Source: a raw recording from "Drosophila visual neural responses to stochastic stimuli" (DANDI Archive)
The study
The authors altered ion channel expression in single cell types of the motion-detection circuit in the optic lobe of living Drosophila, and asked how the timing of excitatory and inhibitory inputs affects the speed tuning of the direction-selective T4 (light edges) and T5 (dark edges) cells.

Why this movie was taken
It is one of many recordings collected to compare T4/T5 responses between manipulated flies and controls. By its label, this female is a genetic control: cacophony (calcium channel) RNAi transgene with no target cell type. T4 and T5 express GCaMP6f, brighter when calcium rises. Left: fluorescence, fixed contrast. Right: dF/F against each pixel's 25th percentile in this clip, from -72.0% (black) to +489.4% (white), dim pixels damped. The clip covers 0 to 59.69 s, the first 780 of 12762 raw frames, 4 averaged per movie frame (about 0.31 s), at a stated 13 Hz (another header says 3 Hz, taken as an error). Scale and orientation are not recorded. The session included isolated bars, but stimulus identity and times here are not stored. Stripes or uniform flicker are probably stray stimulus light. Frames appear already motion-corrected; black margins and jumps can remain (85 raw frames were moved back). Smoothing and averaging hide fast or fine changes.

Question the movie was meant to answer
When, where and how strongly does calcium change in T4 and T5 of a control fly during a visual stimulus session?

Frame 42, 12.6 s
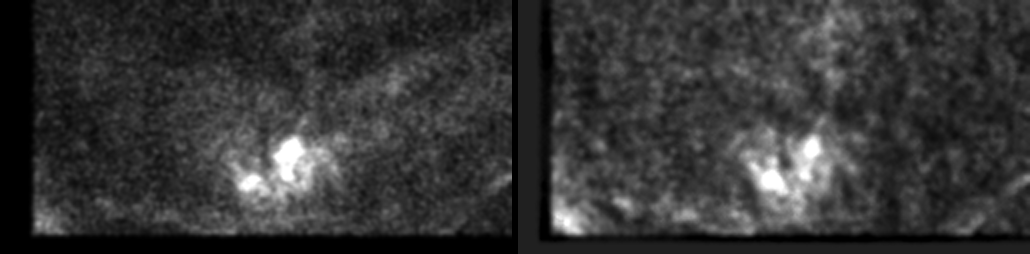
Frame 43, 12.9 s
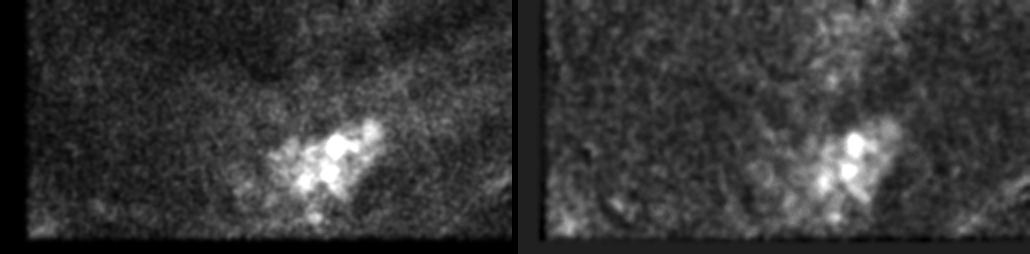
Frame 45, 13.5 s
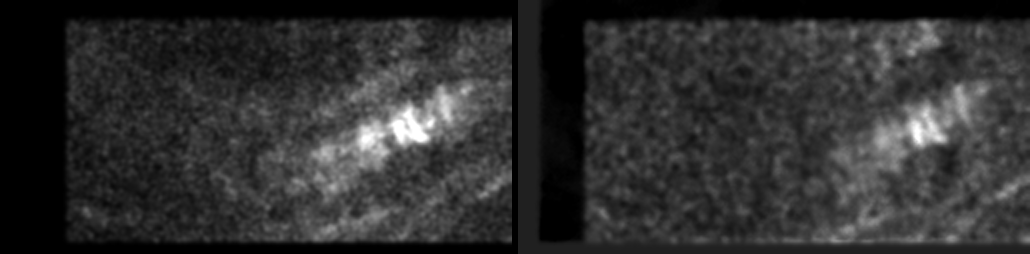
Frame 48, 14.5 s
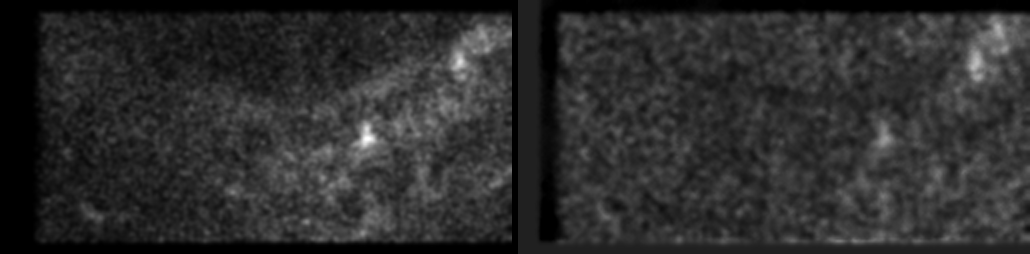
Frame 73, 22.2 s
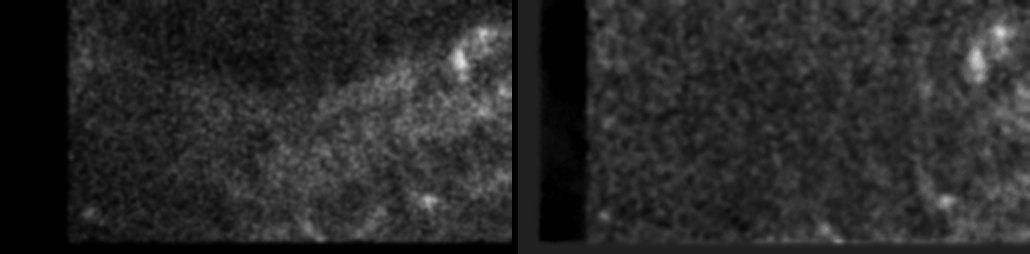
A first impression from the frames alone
The two sweeps in each direction may be a bright edge and then a dark edge, so T4 and T5 would be driven in turn. Timings in the notes fit one scheme. Scattered light is high at about 9-26 s and 33-50 s and rises again near 57.5 s, a spacing of about 24 s. Each bright period holds two sweeps in the same direction, about 12 s apart. The rightward sweep starts about 2.4 s after the light rises, and its second pass ends near the time the light falls. The leftward sweep starts almost as the light rises, and its second pass ends about 2 s before the light falls. This mirror symmetry is what I would expect if a bright edge fills the screen in about 5 s, the screen stays bright, and a dark edge then clears it, with the imaged receptive fields lying toward one side of the display. In other work T4 prefers light edges and T5 dark edges. The first sweep would then be mainly T4 and the second mainly T5, in the same tissue and with one indicator. The polarity is my inference.

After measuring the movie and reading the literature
Bright then dark edges drive fly motion cells
In this fly, and less completely in five others, one wave of calcium crosses the motion-cell layers while stray screen light is rising and a second follows in the same direction about 12.3 s later while it is falling, as expected if a bright edge and then a dark edge crossed the screen, although no stimulus log was available to prove it.

Two tests the claim needs could not be made: there is no stimulus log, and T4 cannot be separated from T5 in these pixels. What follows supports the timing well and the stimulus by inference; the cell types rest on earlier work.

T4 prefers moving light edges and T5 dark edges, and their terminals are layered by preferred direction (PMC7069908; PMC5582866). The first reader proposed that paired sweeps are answers to a bright and then a dark edge.

In the main movie stray light climbs, stays high and falls, twice, and a third climb begins near 57 s. The offset is nearly the same in dim and bright pixels, as stray light would be. Four sweeps of calcium cross the field, two rightward and two leftward, all four with the expected slant. My first delay estimate used search windows already about 12.3 s apart, so I repeated it by sliding each first sweep over the whole movie. The best match came 12.31 s later in both directions.

Across six flies, 21 of 24 sweeps have the expected direction, 8 of 12 pairs have 12.31 s as the best lag, and 9 of 12 light cycles are clearly ramps rather than steps. The exceptions matter. Fly 3041, with much image motion, fails the lag test both ways; 2965 and 2637 fail it leftward; 2423 has too little stray light to test ramps. Two sweeps have the wrong slant and one is at noise level. The main movie's second rise is fitted as 1.4 s rather than 5 s. Layer maps separate direction fully in only three of six flies.

Processing is unlikely to have made this. Averaging four frames blurs time to 0.31 s but cannot create ordered sweeps; the sweeps and ramps were measured in the fluorescence panel, not dF/F; and 2654, with no frames reported moved back, shows all four sweeps. Motion correction probably does explain some dips and failures. The clip is the first 780 of 12762 frames, so each sweep is seen once per fly.

The simplest cause is a bright edge filling the screen and a dark edge clearing it, then the reverse direction (0.88). An upper band favouring brightening, as T4 dendrites might, appears in two of five flies and not in the main one. Nearest in print, PMC13211874 began T4/T5 recordings with light and dark edges in four directions to identify terminals. The source paper was unreadable here. This helps label an unlogged stimulus, but the biology is expected.

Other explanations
1) Bright bar, or equal polarity in both sweeps: light stays high between sweeps and falls around the second; about 0.04. 2) Uniform fade plus a separate moving pattern: the ramp alone cannot exclude it, and some activity outside the main sweep (8-10.5 s and after 57 s in 2654 and 2965) could be a response to light onset or other motion; about 0.07. 3) Background is GCaMP haze: against, the offset is nearly independent of baseline in main, 2654, 2965 and 2637; in 3041 it falls from 11.8 to 4.9 in the brightest bin, and 2423 has too little light. 4) Image motion makes the sweeps: against, 2654 has 4 of 4 sweeps with no frames reported moved back. 5) The same terminals answer both polarities: not excluded.

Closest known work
Nearest: PMC13211874 (opened, passages): T4/T5 recordings always started with ON and OFF edges in four directions, full contrast, 20 deg/s, to identify T4 and T5 terminals. Same type of stimulus and place in the session; differs in group, pseudorandom order and use of a log. PMC7069908 (opened, passages): review, T4 selective for ON edges, T5 for OFF edges, four layers by direction. PMC5582866 (opened, passages): ON and OFF edges used to measure T4 and T5 separately in each layer. PMC5047565 (opened, passages): direction-specific sublayers with gratings. PMC5737883 (opened, few passages): not a match. PMC8371135: opened, searched phrases not found. Left as new: only the reading of an unlogged stimulus from stray light in this dataset; no new biology.

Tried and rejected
Against the reading, a check: 2423's second rightward sweep (-1.46) and 3041's second leftward sweep (1.49) have the wrong slant; 2965's second leftward sweep is at noise (0.31 vs 0.51). Best lag was not 12.3 s for 3041 in either direction (27.4, -4.3 s), nor leftward for 2965 (-24.9 s) and 2637 (-24.6 s, r 0.62, with 12.6 s second at 0.57); 2965 rightward won only 0.46 to 0.45. Ramp was not clearly better in 2423 (BIC difference 6 with wrong fitted times, and -8) or 3041's second cycle (1). Both same-direction map correlations exceed all opposite-direction ones in 3 of 6 flies (main, 3041, 2637), not in 2654, 2423 or 2965. In 2423 the fine-scale match was higher between the two bright-ramp sweeps of opposite direction (0.57) than between the two rightward sweeps (0.32), and an up-preferring upper band is missing in 3 of 5. Withdrawn: the 12.3 s delay from a check as independent evidence. Not possible: raw-rate traces, stimulus log, T4/T5 separation.

